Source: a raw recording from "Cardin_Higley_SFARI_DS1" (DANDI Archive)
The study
MeCP2 regulates gene expression; its loss causes Rett syndrome and its excess MECP2 duplication syndrome. The authors image large-scale neocortical activity in awake, head-fixed control, MeCP2 knock-down and MeCP2 overexpression mice.

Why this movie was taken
It is one of many sessions collected to compare these groups; this excerpt was not chosen for its content. It shows female mouse 405, CRISPR MeCP2 overexpression group. The file lists no stimulus. Wheel speed was recorded: the mouse runs throughout, with 2 s means of 18 to 55 cm/s; no face-movement trace is listed. Dorsal neocortex, both hemispheres, is seen from above. GCaMP (470 nm excitation) brightens with pooled neural activity of many cells per pixel; the authors corrected for blood flow. Left: fluorescence, fixed contrast, gamma 0.7. Right: dF/F against each pixel's mean in this clip, -2.1% (black) to +2.5% (white), smoothed, so grey means near the clip mean, not rest. There are 200 frames, 0.3 s apart (0 to 59.7 s), each averaging 3 raw frames. Images are subsampled and enlarged; fine detail and fast events are lost. Midline and rear-vein changes are likely residual blood signal; mottling is noise. No motion or bleaching correction was added for this movie. Scale is not recorded; the view may be rotated or mirrored.

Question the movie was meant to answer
How does activity vary across the dorsal neocortex and over time in this running mouse, and do any changes accompany wheel speed?

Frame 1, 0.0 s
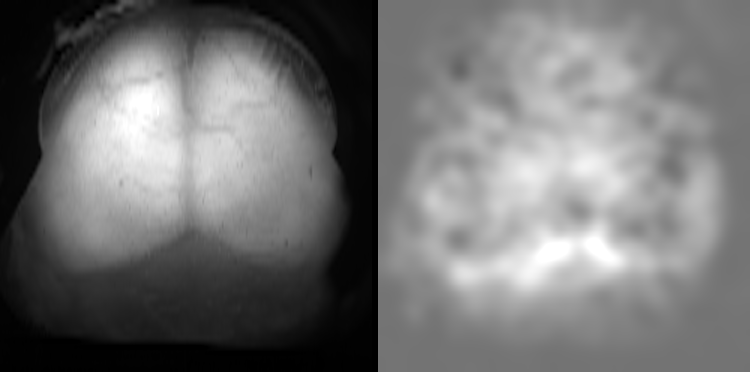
The dorsal neocortex of a running mouse is seen from above: two hemispheres meet at the midline, with motor areas toward the front, somatosensory areas at the sides, and visual and retrosplenial areas toward the back. When neurons fire, calcium enters them and GCaMP brightens, so each pixel pools the cell bodies, dendrites and axons of many cells, weighted toward the upper layers. Callosal axons and shared thalamic and neuromodulatory input usually keep the hemispheres in step. In other mice, running raises arousal through cholinergic and noradrenergic inputs and changes activity widely. Here the mouse never stops, so the test is whether activity follows changes in speed; MeCP2 overexpression may alter that coupling, but one animal cannot show it.

At the start, much of the cortex sits slightly above its clip mean, with two roughly matching patches of higher signal beside the midline in central to posterior cortex, consistent with a shared bilateral drive. The strongest signal is a pair of bands along the posterior cortical margin. They follow the rear veins, so residual blood signal probably contributes, and I would not read them as visual or retrosplenial firing. The uneven raw fluorescence mainly reflects expression, illumination and vessels rather than current activity.

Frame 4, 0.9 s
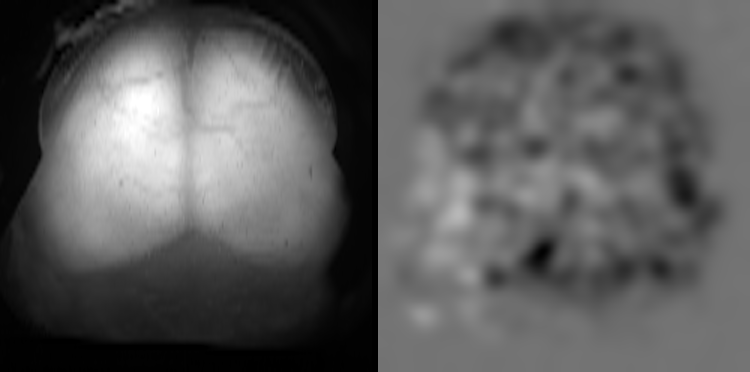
The shared drive subsides unevenly: the broad elevation drops toward the clip mean within 0.3 s, frontal, probably motor, cortex then falls below it, and posterior cortex stays slightly raised on both sides at 0.6 s before fading by 0.9 s. Fewer active neurons, with calcium being pumped out and GCaMP releasing it, could produce this. The first drop, about 1% in one frame, is abrupt for such pooled decay, however, so blood signal or a processing effect at the start of the excerpt may contribute.

The bands along the rear veins turn from strongly positive to negative within one frame. This supports a non-neuronal source, but it seems too quick for a slow blood-volume change alone. The surface vessels hardly shift, so pulsation or pressure in the veins is more likely than sliding of the brain. By 0.9 s one posterior lateral cortex remains raised while the opposite lateral edge is low. With no sideways shift of the vessels, one-sided sensory activity or uneven blood signal is the likelier reading. Mean running speed over these 2 s is 39 cm/s; a single mean cannot link the decline to running.

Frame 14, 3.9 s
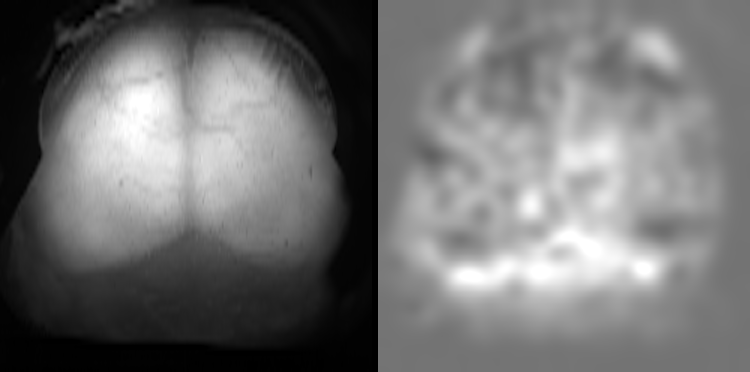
Medial and posterior cortex shifts from weak, rapidly changing activity to a broad elevation, probably a brief drive shared by both hemispheres. Posterior cortex dips on both sides at 1.8 s; posteromedial cortex then rises by about 1.4% at 2.7 s, together with the rear veins, and posterior cortex dips again at 3.3 s. These swings last a frame or two, too short to show a lasting change in state. By 3.9 s, within 0.6 s, both hemispheres rise, more strongly beside the midline on one side. Calcium entry during a burst of firing could raise GCaMP this fast.

The strongest rise again follows the rear veins, and paired patches appear at the frontolateral margins, so blood signal probably adds to any neural activity. This resembles the pattern at 0 s, making a processing effect unique to the start less likely. The one-sided lateral signal at 0.9 s was gone by 1.5 s, so it gives no evidence of sustained sensory activity. Mean speed rises from 39 to 46 cm/s between the first and second 2 s, but the cortical rise comes only at the end of the second, so a running link remains open.

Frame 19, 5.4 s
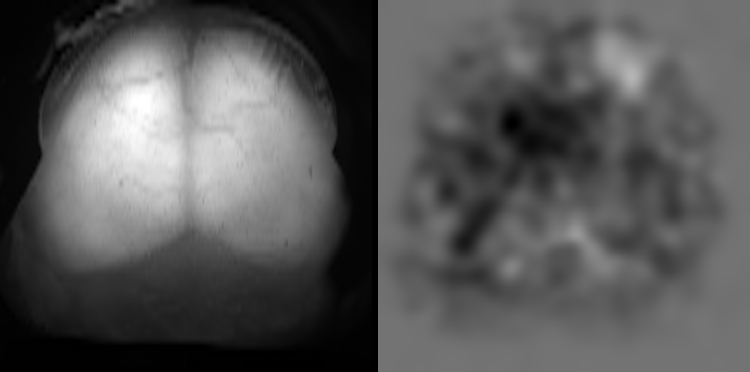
The burst that began at 3.9 s peaks and then winds down from front to back, so posterior, probably visual and retrosplenial, networks seem to hold their activity longer than frontal and central ones. Posterior and medial cortex is highest in both hemispheres at 4.2 s. Central cortex returns toward its clip mean by 4.8 s while posterior cortex stays raised, and that too fades by 5.1 to 5.4 s. This decline of about a second fits falling firing plus GCaMP's slow calcium release. At 4.5 s the bands along the rear veins weaken while the neighbouring cortex stays elevated on both sides, so blood signal alone is unlikely to explain the posterior rise.

By 5.4 s central to frontomedial cortex, probably motor and limb somatosensory, falls well below its mean, more in one hemisphere. Reduced firing is plausible, but delayed vasodilation, incompletely corrected, could also darken it. The narrow oblique dark strip in posterior cortex, on one side only, may be vascular.

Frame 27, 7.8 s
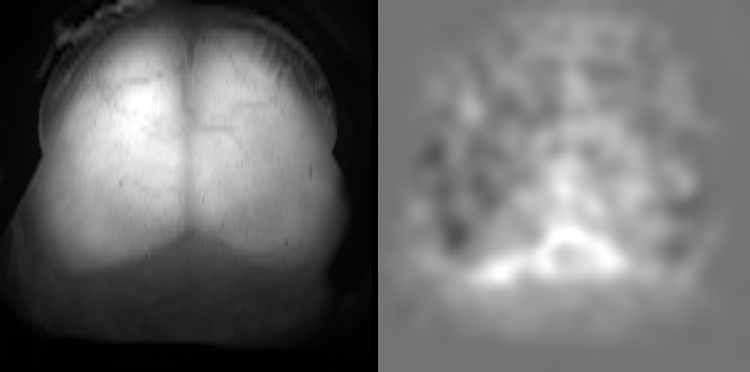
Posteromedial cortex, probably retrosplenial and medial visual areas, switches on again in both hemispheres after the lull deepens and spreads to posterior and lateral cortex at 5.7 s. It already rises at 6.0 s, while the rear veins are still slightly below their mean, and reaches about 1.1% at 6.3 s while lateral, probably somatosensory, cortex stays low. The rear-vein bands become strong only at 6.6 s, so the rise probably includes shared neural firing. By 6.9 s the elevation is gone and the veins are partly negative; that one-frame collapse is fast for pooled GCaMP decay, so a non-neuronal component is likely too.

After a near-mean pause, signal jumps at 7.8 s, strongest along the rear veins and midline, with a weaker spread into medial cortex. I trust this one less as firing. In other head-fixed mice, heart-related fluctuations run at 7 to 13 Hz (PMC6893036); with raw frames about 0.1 s apart, aliased pulsation could produce such flicker. Mean speed changes only from 38 to 41 cm/s between 4 to 6 and 6 to 8 s, so neither rise has a clear running correlate.

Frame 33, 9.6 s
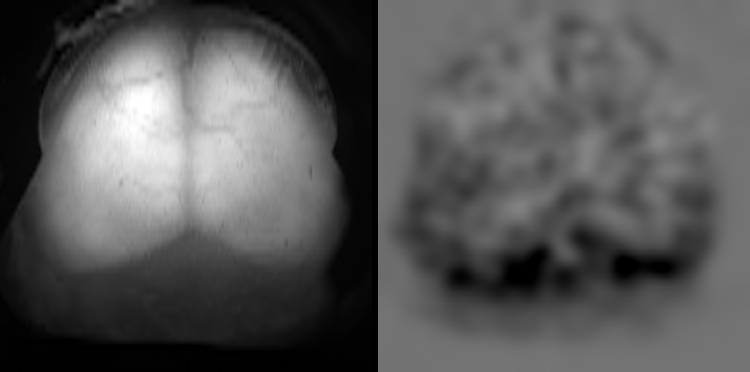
Lateral cortex in one hemisphere, probably somatosensory and perhaps whisker cortex, stays active while the shared drive ends. Its signal is already patchily raised at 8.1 s, stands out at 8.4 and 8.7 s as the rest of the cortex falls to or below its mean, shrinks toward the lateral edge at 9.0 s and is lost by 9.3 s. Nearly a second in one place fits local firing followed by GCaMP decay, perhaps from one-sided whisker or body contact. The opposite lateral edge darkens at 8.7 s, but the surface vessels do not shift sideways and the patch first lies inside the cortex rather than along its border, so a brain shift is unlikely.

At 8.1 s medial cortex remained raised as the rear-vein bands weakened, so the 7.8 s rise was probably more neural than I allowed. Those bands then go dark, bright, neutral and strongly dark by 9.6 s, while most cortex stays near its mean or slightly below, further evidence for a vascular source such as pulsation.

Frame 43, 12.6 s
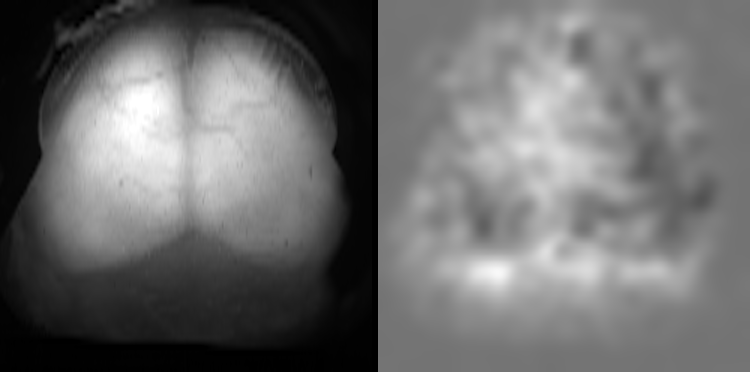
Frontomedial and central cortex, probably motor and limb somatosensory areas, dips and then becomes active, unlike the earlier posterior bursts. From 11.1 to 11.4 s the dip covers medial cortex in both hemispheres; by 11.7 s it is weaker and mainly in one. By 12.0 s, signal has risen in medial cortex on both sides, more in the opposite hemisphere, and it stays high at 12.6 s. A shared arousal or movement-related drive could cause this, with calcium entry explaining the fast onset. Parts of posterior cortex remain low, so the drive is not uniform.

The rear-vein bands are only mildly raised at 12.0 s and strong at 12.6 s, so the central rise probably includes neural firing. They had stayed dark from 9.6 to 10.5 s, about a second, which suggests that slower blood-volume changes add to pulsation. The one-sided posterolateral patch at 11.1 s is mostly gone by 11.7 s. Mean speed is 51 cm/s during the dip and 44 cm/s once activity rises; one such pairing cannot establish a running link.

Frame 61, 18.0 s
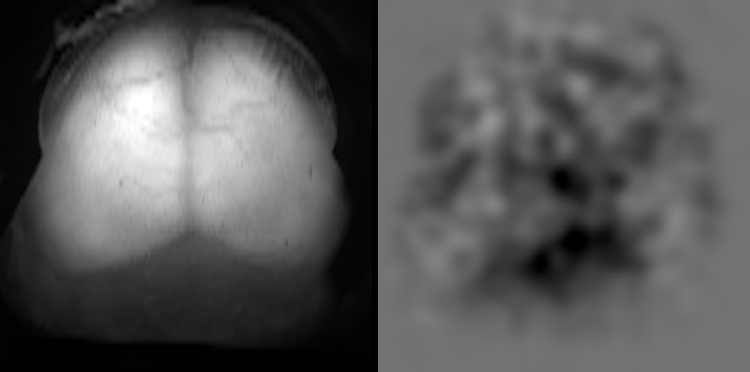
Posterior, central and lateral cortex, probably visual, retrosplenial and somatosensory areas, is recruited together in both hemispheres, in the broadest rise so far. The frontomedial burst has subsided by 12.9 s; at 14.4 s both hemispheres are high while frontal cortex is less raised, and the elevation is gone by 15.0 s. The rise fills cortex well away from the rear veins, so shared thalamic or neuromodulatory drive is more plausible than vein signal alone, although a global blood signal could still contribute.

Then posterolateral cortex, probably visual, stays mildly raised in one hemisphere from 15.6 to 17.4 s, with a brief return to its mean at 16.8 s, while the other side is slightly low. Its band partly follows the rear margin, so vein signal may add to local firing. Cortex beside the posterior midline sinks meanwhile: small dark spots appear at 15.3 s, and the low zone is deep at 16.5 to 17.1 s and again, on both sides, at 17.7 to 18.0 s. Retrosplenial firing may be falling, but the spots recur along the midline, so blood-volume change in its large vein is at least as likely. Mean speed is 52 cm/s during the broad rise and 46 to 48 cm/s afterward, too small a difference to explain the collapse.

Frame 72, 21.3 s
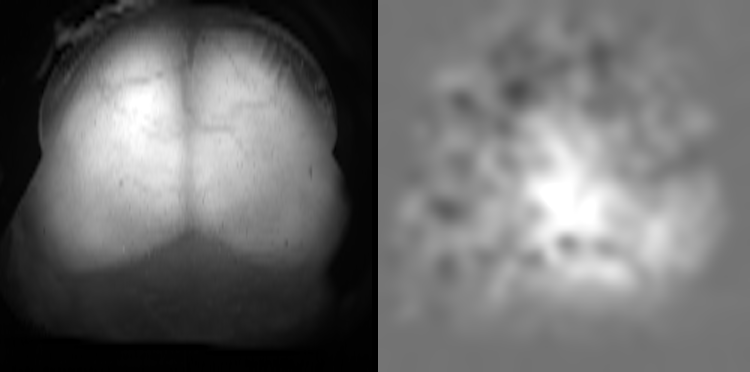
Posteromedial cortex, probably retrosplenial and medial visual areas, becomes strongly active after a fluctuating lull. Its midline trough largely lifts by 18.6 s, gives way to a brief rise at 18.9 s and returns at 19.5 to 20.1 s; such fast swings weaken my explanation of a slow blood-volume change alone. By 20.7 s posterior cortex rises in both hemispheres, and at 21.0 s posteromedial cortex reaches about 2%, spreading into posterolateral, probably visual, cortex of one hemisphere. The rear veins stay at or slightly below their mean in both frames, so shared firing and calcium entry are a better explanation than a signal carried by those veins.

At 21.3 s the rise is equally strong, tighter around the posterior midline and reaching forward along it, while frontal cortex is patchily low. The drive therefore seems to concentrate rather than recruit the whole cortex. The veins and the tissue just behind the cortical margin brighten only now, so blood signal may widen this last frame, and the midline vein could add to the centre of the peak. Mean speed is 46 cm/s just before and 37 cm/s during the burst; one pairing cannot establish a link.

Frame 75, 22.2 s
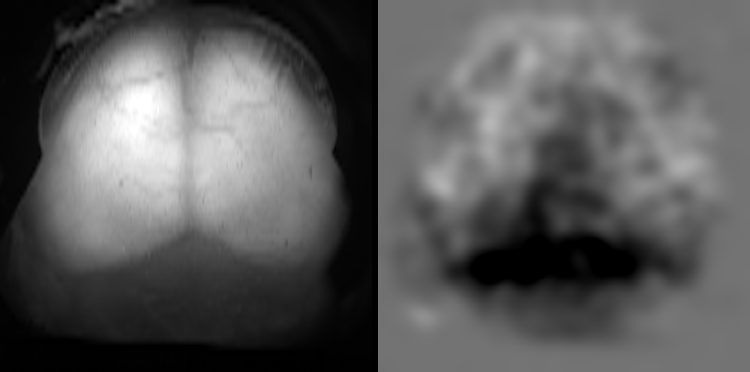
The posteromedial burst ends, and weaker activity is shared more widely, first in central and lateral cortex and then in frontal, probably motor, cortex. Signal at the posterior midline drops from its peak to about 1% within 0.3 s. Lateral, probably somatosensory, cortex is raised on both sides at 21.6 s while frontomedial cortex is still low; frontal cortex rises by 21.9 s and stays modestly raised at 22.2 s. A shared drive reaching these areas in turn is plausible, but the changes are small and patchy.

At 22.2 s the rear veins plunge from near their mean to below the display range, and tissue behind the cortical margin darkens with them. A narrow midline strip, still bright at 21.9 s, also goes dark. Loss of firing cannot readily explain this, and the surface vessels stay in place, so a blood-volume or pulsation change probably dominates, and the nearby retrosplenial dip is uncertain.

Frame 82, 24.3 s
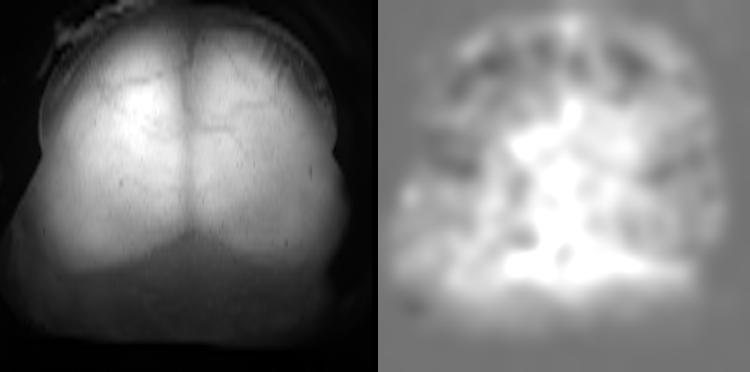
Medial cortex from central to posterior areas, probably including limb somatosensory, retrosplenial and medial visual cortex, becomes strongly active together in both hemispheres, after a brief lull. Signal is weakly raised almost everywhere at 22.8 s, then sinks until nearly all cortex is below its mean at 23.7 s. At 24.0 s a small area beside the posterior midline lifts while the rear veins are still slightly low, and by 24.3 s the rise is intense, about 2% in central cortex, and reaches well forward. Synchronous calcium entry from a shared thalamic or neuromodulatory drive could produce this; lateral, probably somatosensory, cortex rises only about a third as much on both sides, so recruitment is graded.

Firing probably does not explain all of it. The rear veins recover by 22.8 s, plunge again at 23.4 to 23.7 s and are bright at 24.3 s, and the midline vein brightens with them. Blood-volume change or pulsation therefore probably inflates the peak and deepens the preceding dip; the raised central cortex away from the midline is the better neural evidence.

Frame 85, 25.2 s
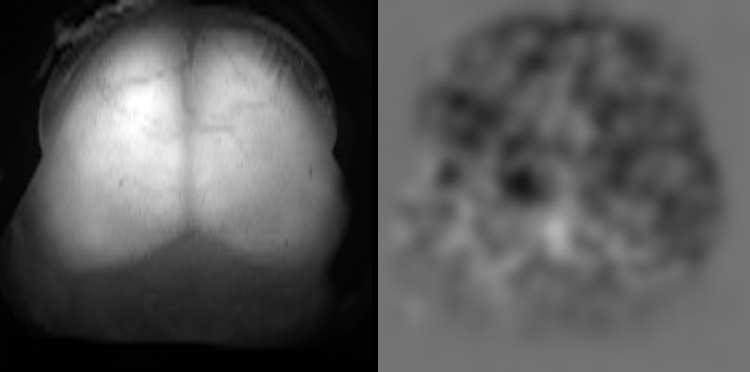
The shared burst winds down from front to back, leaving posterior cortex, probably visual areas, active longest before most of the cortex goes quiet. By 24.6 s the saturated signal along the midline and rear veins has eased, and central and posterior cortex remains raised in both hemispheres, with patches in posterolateral cortex on each side. By 24.9 s mainly those posterior territories stay slightly elevated. Veins and cortex fade together over about 0.9 s, so the vein signal does not separate blood from firing here; the bilateral fade fits falling firing and GCaMP releasing calcium, as after the 3.9 s burst.

By 25.2 s frontal, central and lateral cortex sinks below its mean on both sides, while a small posterior midline zone stays raised. Reduced drive is plausible, but vasodilation about a second after the burst, incompletely corrected, could also darken it. The deepest spot, beside the midline in one hemisphere, was already relatively low at 24.3 and 24.6 s, so a fixed vessel may contribute.

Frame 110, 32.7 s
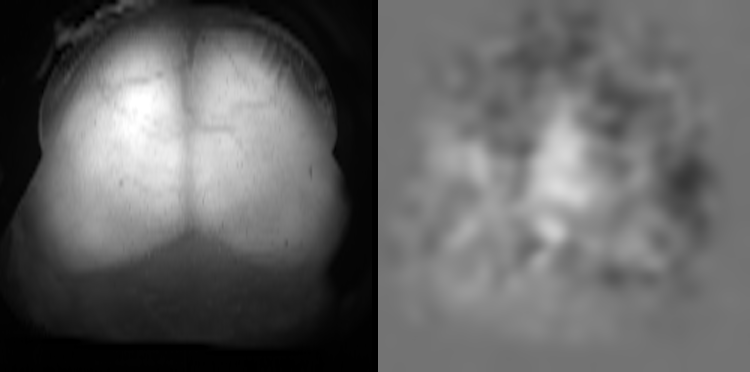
Nearly all of the cortex quiets together at 25.5 s, averaging about 1.2% below its mean, the deepest dip so far, before posterior networks resume separate episodes. The dip comes about 1.2 s after the 24.3 s burst and takes the rear veins below the display range, so lost drive plus incompletely corrected vasodilation fits. The veins turn bright by 26.1 s without a matching cortical rise. From 27.0 to 30.6 s frontal and central, probably motor and limb somatosensory, cortex stays mostly low on both sides, while posteromedial cortex rises at 28.5 and 30.9 s with the veins. Mean speed climbs from 31 to 52 cm/s as this frontal lull sets in, so faster running may accompany it, though blood signal could too. One lateral cortex is deeply low from 27.3 to 27.6 s; the vessels do not shift, so one-sided loss of input or a local blood change is likelier than movement.

By 32.7 s medial cortex from central to posterior areas becomes active in both hemispheres. This rise straddles the midline vein, so blood signal may enlarge it, though most of the rear veins stay near their mean. A dark spot beside the midline keeps its place from 26.4 to 31.2 s through bright and dark frames, which fits a fixed vessel.

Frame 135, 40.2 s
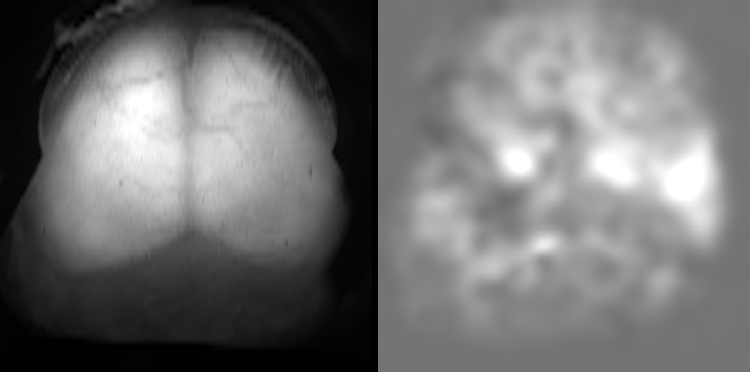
Lateral cortex, probably auditory or posterior whisker areas, switches on in both hemispheres at once, in brief repeated bursts. Matching compact patches appear at 35.1 to 35.4 s, at 37.5 to 37.8 s and most strongly at 39.6 to 39.9 s, when two patches flanking the midline, probably hindlimb somatosensory, join them. By 40.2 s that central pair persists and one lateral patch remains intense while its partner has faded, so this one-sidedness is a late phase of a bilateral event. Rear veins and posterior cortex are dark at 39.6 and 39.9 s, and matched rises at both edges cannot come from a sideways shift, so local firing and calcium entry is the better explanation. Body twitches, whisking or running noise might drive it. In other mice auditory and limb areas depolarise with faster running (PMC5883328); here the bursts occur at mean speeds of 55, 38 and 40 cm/s, so speed alone does not set them.

Before this, the 32.7 s medial activity widens at 33.0 to 33.3 s into a central band including lateral cortex as the rear veins darken, and is gone by 33.9 s. Frontal, probably motor, cortex rises on both sides from 36.3 to 36.9 s; the rear veins brighten too, so that rise is less certain.

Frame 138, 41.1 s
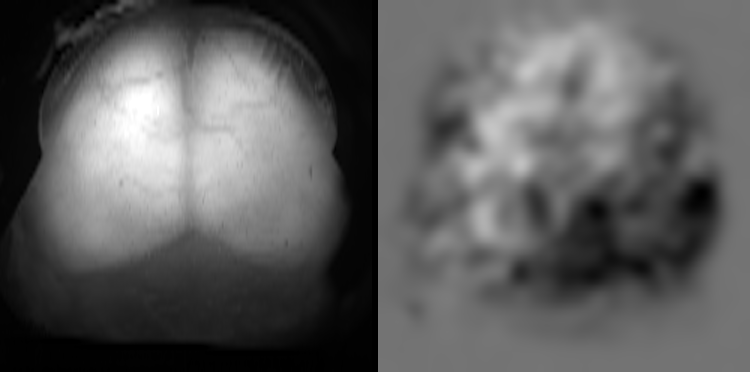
The local burst briefly becomes shared activity, then winds down from back to front, the reverse of the 3.9 and 24.3 s bursts. By 40.5 s the intense lateral, probably whisker or auditory, patch shrinks to a weaker strip along the cortical edge, while most of both hemispheres, including posterior cortex, rises. Callosal or thalamic spread could recruit these areas, but the rear-vein bands brighten too. By 40.8 s firing probably persists most strongly in central and frontomedial, likely limb somatosensory and motor, cortex of the opposite hemisphere, and at 41.1 s frontal cortex is still modestly raised on both sides. Mean speed falls from 40 cm/s to 18 cm/s over 40 to 42 s, the slowest running so far, so this peak accompanies slowing; the burst began before 40 s, however, and 2 s means cannot show which came first.

Posterior cortex falls far below its mean by 41.1 s, mainly in the hemisphere that kept the lateral patch longest, and the lowest lateral spot overlaps that patch. GCaMP decay after firing stops, perhaps with inhibition, could contribute; incompletely corrected vasodilation about a second after local activity fits the overlap. The rear margin darkens too, so blood signal probably deepens the dip.

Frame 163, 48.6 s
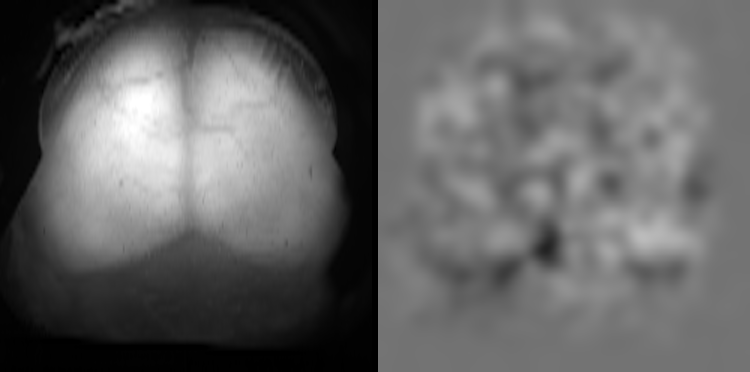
The whole dorsal cortex drops together to its lowest level so far. Posterior cortex first rises on both sides by 42.0 s; the signal then sinks at 42.3 s and averages about 1.3% below its mean at 42.6 s, with posterior and lateral cortex of one hemisphere below the display range, and mostly recovers by 43.2 s. Lost drive and delayed vasodilation about 2 s after the 40.2 to 40.5 s burst could combine; the rear veins and tissue behind the cortical margin darken too, so silenced neurons alone are unlikely. Mean speed picks up from 18 to 31 cm/s around this dip, one pairing only.

The earlier lateral dip had almost gone by 42.0 s, so the low signal that remains there until 44.4 s mainly follows the global drop, probably a slow vascular recovery. Posterior and central cortex rises in both hemispheres at 44.7 s, partly along the midline vein. By 45.9 to 46.2 s posterior cortex is low and frontal, probably motor, cortex modestly raised. At 48.0 s a rounded medial area, probably limb somatosensory and retrosplenial, rises by more than 1% on both sides while the rear veins stay dark, so shared firing is the better explanation. By 48.6 s activity is weak and patchy, with one posterolateral territory raised.

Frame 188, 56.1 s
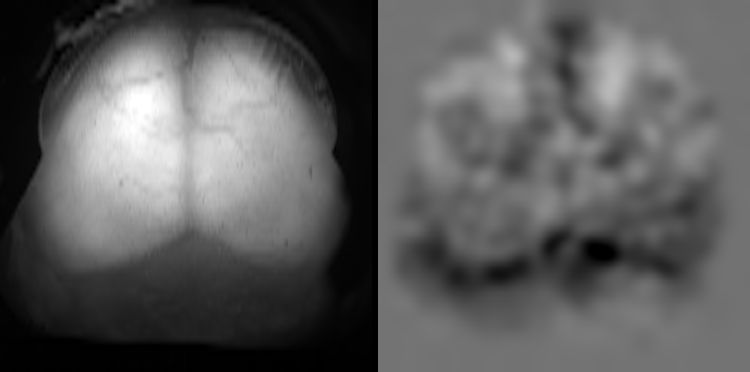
Posterior cortex, probably visual and retrosplenial, rises in both hemispheres after being low at 51.0 s, peaks near 2% at 51.9 s and fades by 52.5 s. Frontal, probably motor, cortex then sinks progressively over more than a second, to about 1.5% below its mean at 53.4 s, when central cortex is low as well and posterior cortex slightly so. Posterior and lateral cortex recovers first and is high from 54.0 to 54.6 s while frontal cortex lags. The pattern then reverses: frontal cortex rises on both sides at 55.2 to 55.8 s as posteromedial cortex and the rear veins go dark. A shift in drive between sensory and motor networks is plausible, and so is frontal vasodilation. The surface vessels move far too little for front-to-back brain movement to cause this, but the bright rear veins at 51.6 to 54.6 s suggest that blood volume inflates the posterior signal.

Mean speed is 49 cm/s while frontal cortex is lowest and 34 cm/s as it rebounds, so frontal activity falls during faster running here, in one pairing. At 49.5 s the paired lateral, probably auditory or whisker, patches return weakly, more in one hemisphere. At 56.1 s frontomedial patches are still raised beside a dark midline, inside the cortex, so motor firing is plausible.

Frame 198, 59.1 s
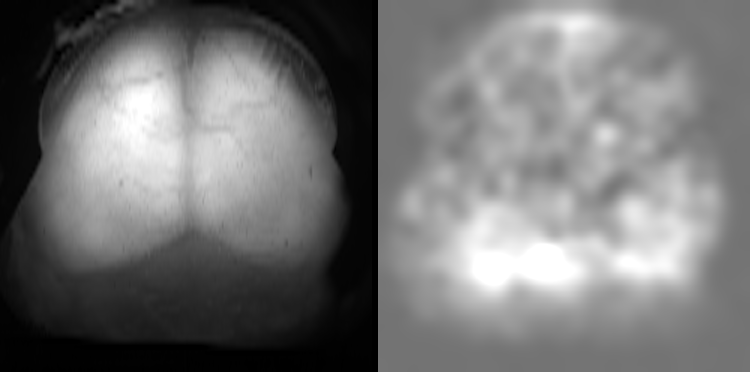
Frontomedial and central cortex, probably motor and limb somatosensory, stays active briefly, then quiets before posterior cortex, probably visual and retrosplenial, surges. By 56.7 s the paired frontal patches have broadened through both hemispheres; they fade by 57.0 s, and most cortex lies below its mean from 57.6 s, lowest at 57.9 s. The rear veins stay dark, to varying degrees, throughout this fade, so their signal does not track it and falling firing is the better explanation.

At 58.5 s posterior cortex is deeply low, mainly in one hemisphere, yet by 59.1 s it is strongly raised in both. Patches inside posterolateral cortex suggest shared calcium entry, but the rear veins and tissue behind them swing from dark to saturated, so blood signal probably supplies much of the peak. The frontal rim brightens too, as a broad blood or global signal would predict. Mean speed is 43 cm/s over 56 to 58 s and 34 cm/s over 58 to 60 s, so the surge comes while running is slower, but within that 2 s mean the cortex is both very low and very high, and no link can be drawn.

